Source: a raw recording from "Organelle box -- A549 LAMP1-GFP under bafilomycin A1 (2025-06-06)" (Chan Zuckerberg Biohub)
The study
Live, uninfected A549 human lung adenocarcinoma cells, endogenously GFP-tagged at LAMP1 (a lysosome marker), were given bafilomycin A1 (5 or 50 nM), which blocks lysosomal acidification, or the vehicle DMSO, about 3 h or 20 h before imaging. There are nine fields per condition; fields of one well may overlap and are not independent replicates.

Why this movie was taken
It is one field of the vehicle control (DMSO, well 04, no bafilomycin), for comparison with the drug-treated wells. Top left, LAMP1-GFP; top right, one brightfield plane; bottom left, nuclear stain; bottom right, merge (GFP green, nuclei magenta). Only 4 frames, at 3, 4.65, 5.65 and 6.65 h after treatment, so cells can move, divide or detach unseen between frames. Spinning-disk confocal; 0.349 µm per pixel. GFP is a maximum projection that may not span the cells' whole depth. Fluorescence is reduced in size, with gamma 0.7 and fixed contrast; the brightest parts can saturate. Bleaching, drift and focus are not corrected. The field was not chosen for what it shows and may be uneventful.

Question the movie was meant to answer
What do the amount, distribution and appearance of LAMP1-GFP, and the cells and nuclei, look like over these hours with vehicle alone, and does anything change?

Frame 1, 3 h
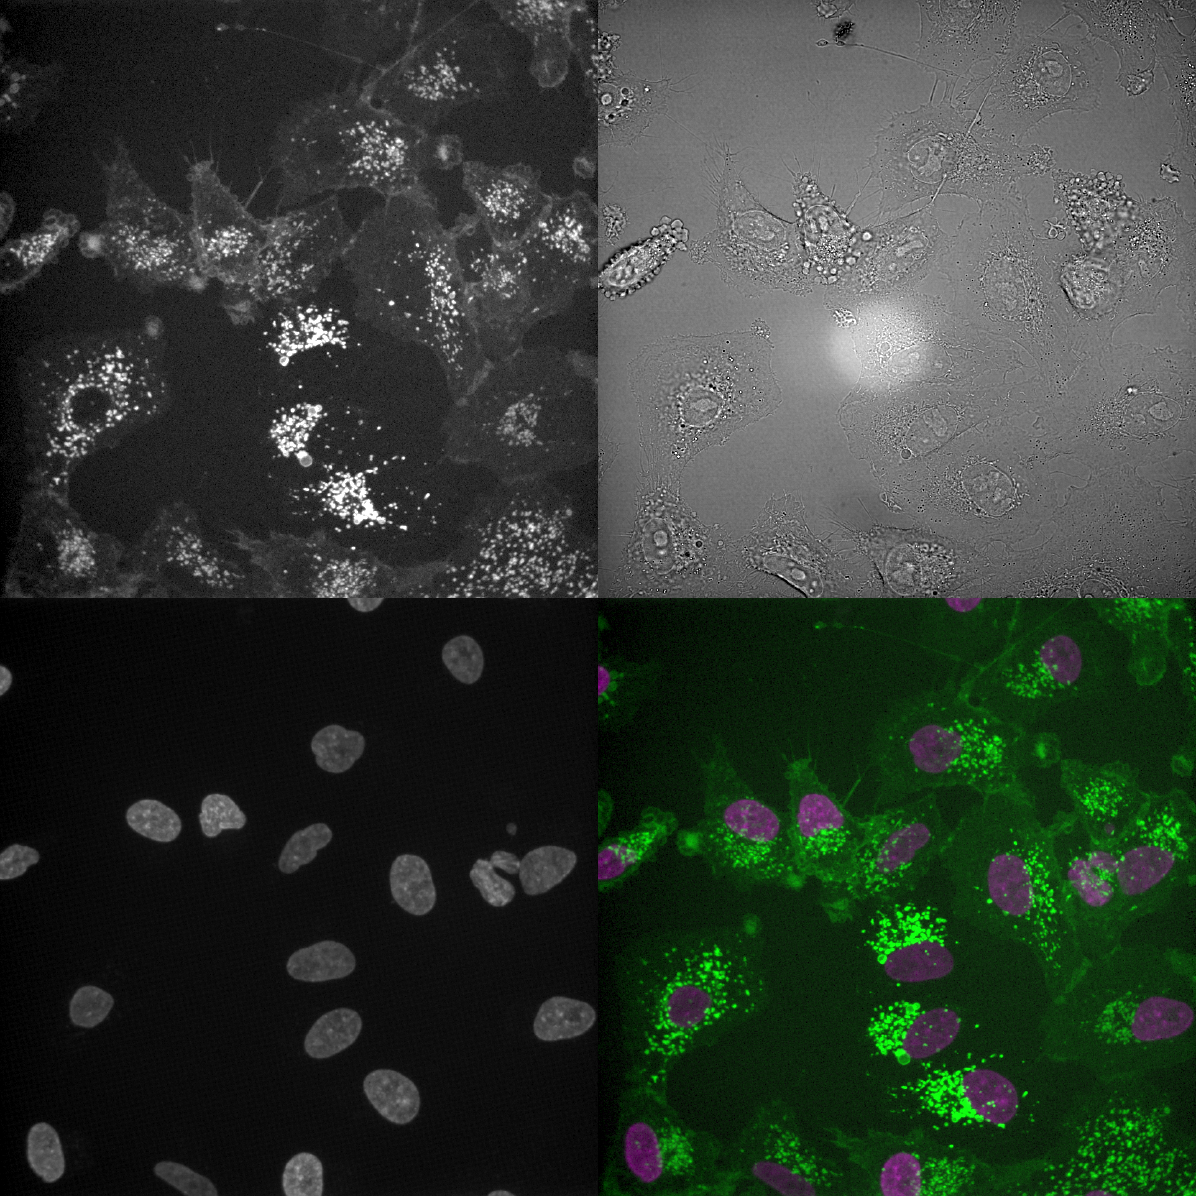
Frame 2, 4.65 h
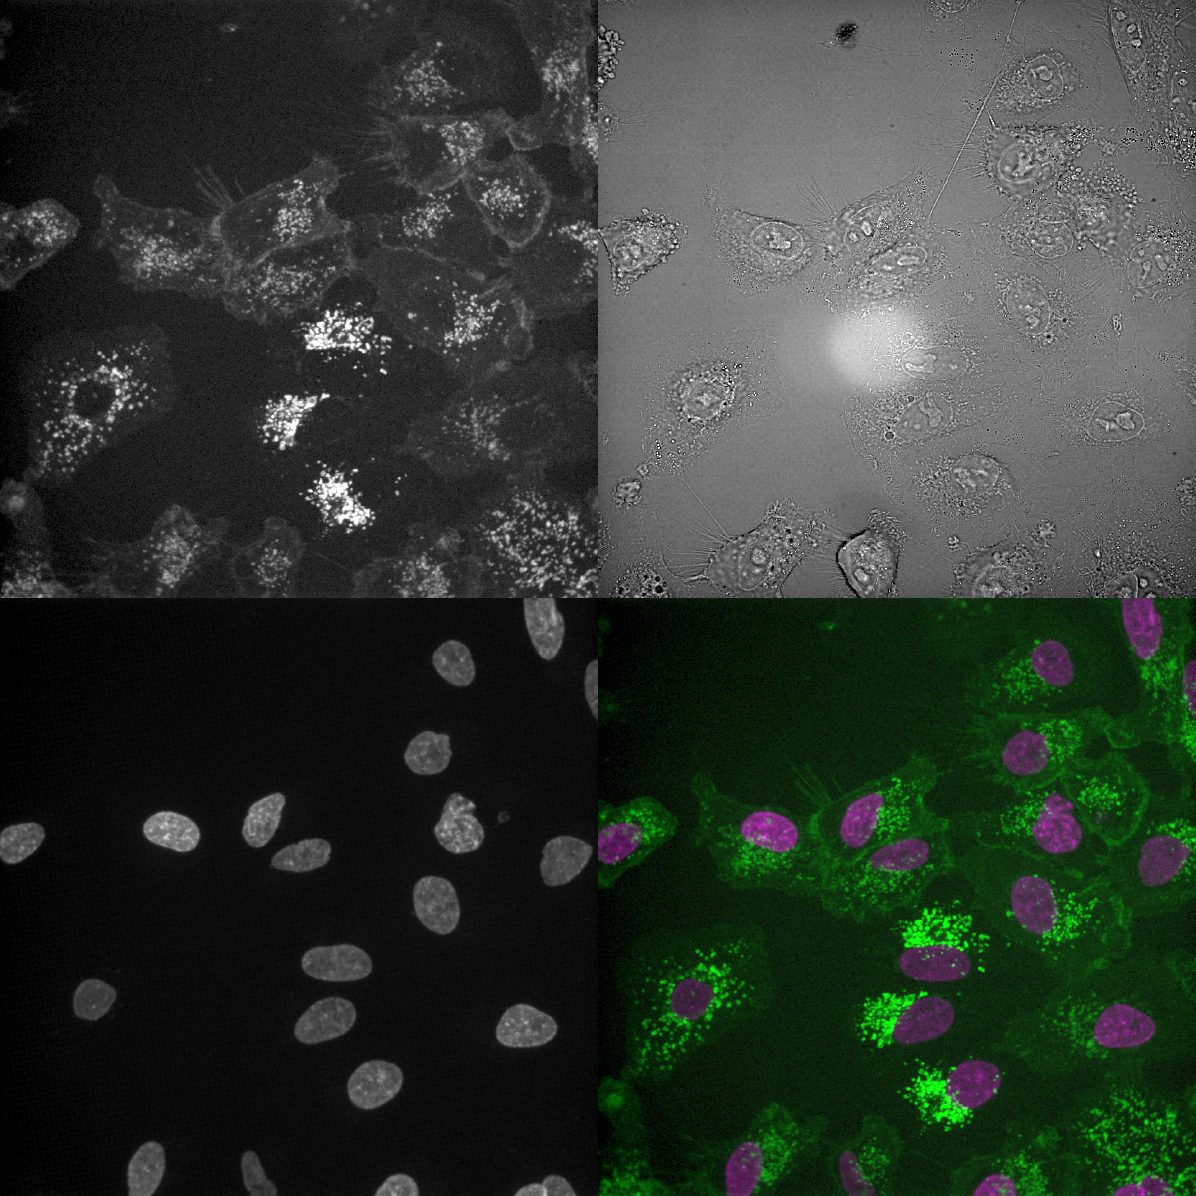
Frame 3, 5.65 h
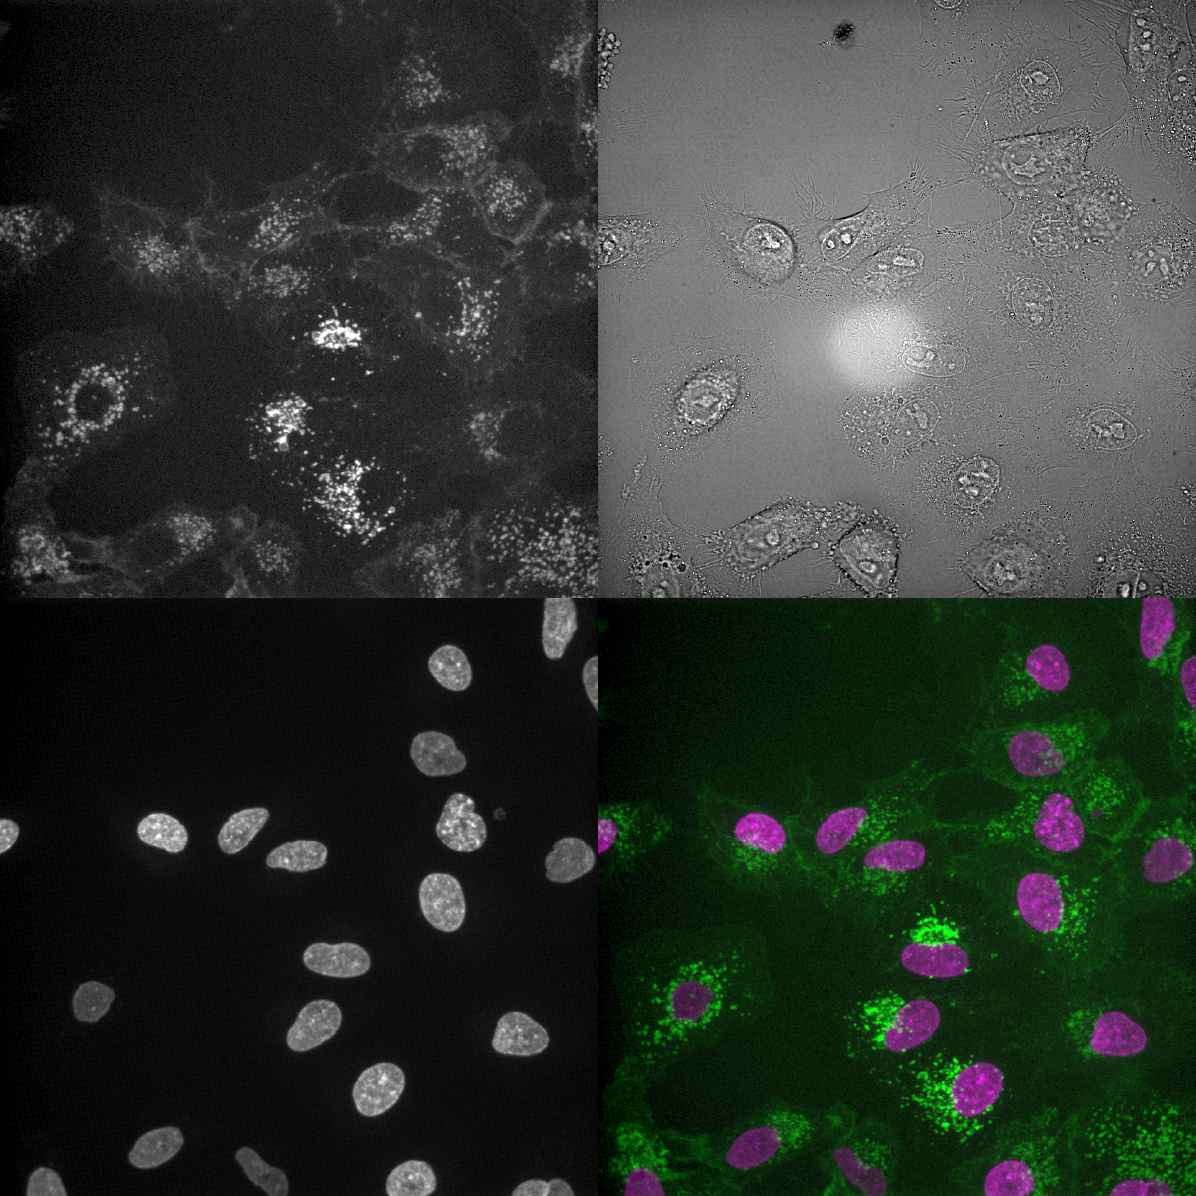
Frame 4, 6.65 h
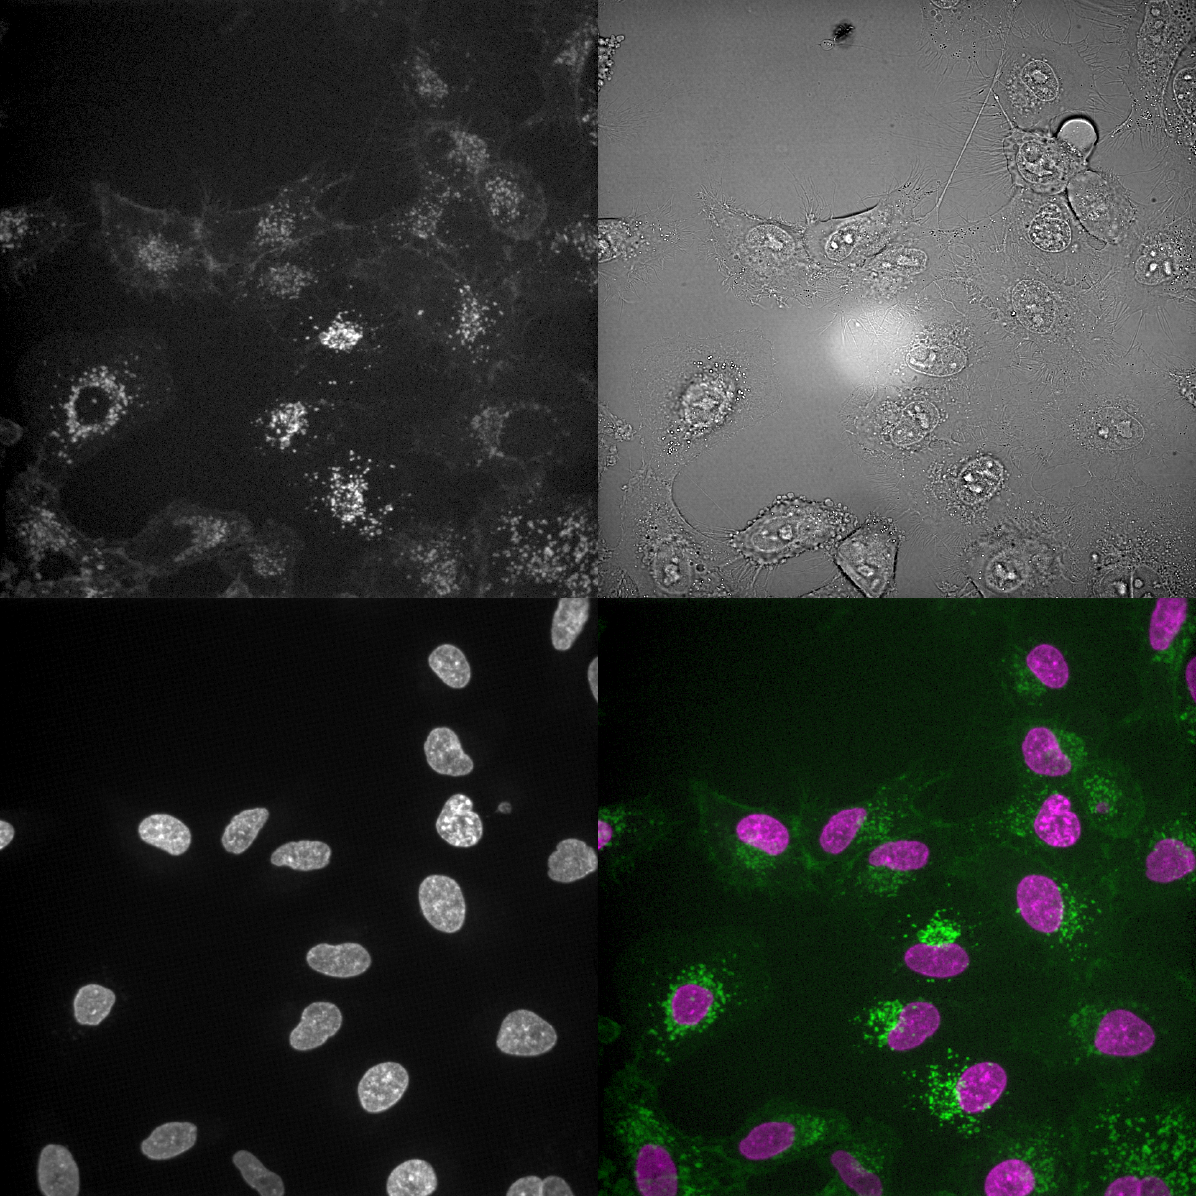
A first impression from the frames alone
Three adjacent cells have far brighter LAMP1 puncta but little visible surface LAMP1. Seen: the trio's puncta are much brighter than all neighbours in every frame, while dimmer neighbours show clear surface outlines. Higher expression alone would be expected to raise both pools. Inference: adjacency suggests a shared lineage, with possible causes including altered LAMP1 trafficking, slower lysosomal turnover, extra tagged alleles, or autofluorescent storage material that is not LAMP1. Similarly bright cells occur in another field of this well according to the earlier notes. Saturation and fixed contrast limit a ratio.

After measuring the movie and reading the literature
Rare cells: brighter lysosomes, almost no surface LAMP1
In lung cancer cells carrying a glowing lysosome tag, 5 of 111 cells measured, all in two fields of one untreated well, had at least twice the usual lysosome brightness yet almost none of the faint outer-membrane glow of other cells; why is untested.

The cause is untested: no genotype, antibody stain or spectra exist here, and the missing surface signal is shown only in the first two frames.

Most A549 cells in this vehicle well show LAMP1-GFP in lysosomal puncta and in a fainter sheet with edges and filopodia, taken as the cell surface. Three neighbours in mid-field have far brighter puncta, while their spread bodies, plain in brightfield, are near cell-free background in GFP.

I undid the display gamma, fitted a cell-free background and measured 111 cells in the first frames of six movies. Picking by puncta alone gave 5 of 111: the trio (3 of 12 in its field) and an adjacent pair (2 of 17) in another field of the same well. Puncta were 185-238 against a maximum of 134 elsewhere; diffuse signal was -0.3 to 1.8 against a median of 6.3. With either background model the five have the lowest diffuse values in their fields, and none of 15 ordinary cells with equally large nuclei is as low. These are two clusters in one well, so effectively two events.

The same five remain the only cells above 1.9 times their field's median puncta in frames 2, 3 and 4, in the five fields scored. Their diffuse signal stays lowest or nearly so in frame 2, then merges with fading neighbours.

Against the reading: a ring-based diffuse measure and an earlier vesicle total separated the cells poorly; one flat neighbour is as dim; and the pair fades more slowly than its neighbours, which saturation may explain but storage autofluorescence could too. The trio fades like neighbours (0.43-0.45 v 0.41-0.59).

The maximum projection could omit surface lying outside its planes, and size reduction and clipping blur and cap puncta. These could lower the diffuse signal of a thin cell, but not brighten its puncta; clipping understates them.

By inference, a minor clone or reporter variant is most likely (about 50%), since the other cells show a weak positive relation between the two pools. A trafficking state is next (about 25%). The nearest paper opened, on Arl8b, shows that recycling can set the surface pool, but after knockdown and in the opposite direction; senescent fibroblasts also gain surface LAMP1. What is left as new is the description of these five cells. The record does not mention them. Sequencing the tagged locus and staining surface and total LAMP1 in sorted bright cells would decide.

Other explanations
1. A physiological state with faster surface retrieval or less recycling plus more lysosomal LAMP1 (slow turnover, TFEB-like expansion, large-cell or senescent-like state). About 25%. For: field 000001 pair has very large nuclei; dense juxtanuclear lysosomes. Against: no intermediates seen among 111 cells; puncta do not rise with nuclear area in ordinary cells (Spearman 0.02); published senescent fibroblasts gain surface LAMP1 (PMC12419843). Not tested directly.

2. Geometry or z-range: thin cells whose surface signal sinks into background or lies outside the projected planes. About 10%. For: one dim flat neighbour lamella (17.8); cell height was not measured. Against: 0 of 15 ordinary cells with equally large nuclei were as low; brightfield texture of the five (10.6-21.9) is within the ordinary range (8.9-20.3 for 10th-90th percentile, slightly exceeded by one), and diffuse does not track texture (rho 0.06-0.10). It cannot explain the brighter puncta.

3. Autofluorescent storage material. About 10%. Against: trio signal falls to 0.43-0.45 of frame 1, neighbours to 0.41-0.59, so fading is GFP-like, and large vesicles have bright rims. For: in the field 000001 pair, brightness relative to the field median RISES from frame 2 to 4 (3.4 to 3.8 and 3.9 to 4.9), i.e. it fades more slowly than its neighbours; relief of saturation may explain this but was not separated. Large vesicles also have some signal inside. No spectra.

4. Display, drift, focus or saturation. About 5%. Against: neighbours in the same frame under the same contrast differ; saturation and halo from bright puncta would weaken, not create, the difference.

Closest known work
Nearest paper opened: PMC13193097 (passages). Same: the balance of surface and lysosomal LAMP1 is set by trafficking; Arl8b loss increases recycling to the surface, and the effect differs between cell lines. Differs: a knockdown in HeLa and other lines, opposite direction, not spontaneous variation between neighbouring cells.
PMC12419843 (passages opened): total and surface LAMP1 rise together in senescent IMR-90 fibroblasts; here surface is nearly absent.
PMC8836802 (search abstract only, not opened): lysosomes inherited asymmetrically in neural stem cells; nothing on surface LAMP1 in the abstract seen.
PMC12346671 (search abstract only, not opened): reducing random-integration false positives in knock-in pools; relevant to the reporter explanation.
Left as new: only the description of 5 of 111 A549 LAMP1-GFP cells with bright puncta and missing diffuse signal. Ten searches gave no direct match; that is limited to titles and abstracts.

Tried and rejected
Vesicle total by top-hat did not separate the trio in frame 1: it undercounts dense clusters and saturates, and flat neighbour (90,408) scored higher. It was replaced by a 95th percentile with a cell-free background fit, chosen after seeing the cells; the picture is unchanged with a lower-order background. Ring-based diffuse signal separates poorly. Diffuse signal in frames 3-4 does not separate the cells. One ordinary cell at -9.5 is a background extrapolation error in other5. Texture was tried as a thickness proxy and is not special in the five; an earlier statement that the pair is not unusually thin was not measured and is withdrawn. Nuclear stain is not different in the trio (62-74 v 66) but is higher in the pair (92-107 v 77). Later frames of well 01 were not used because its cells round up. Nuclear areas in field 000001 may be affected by touching nuclei.

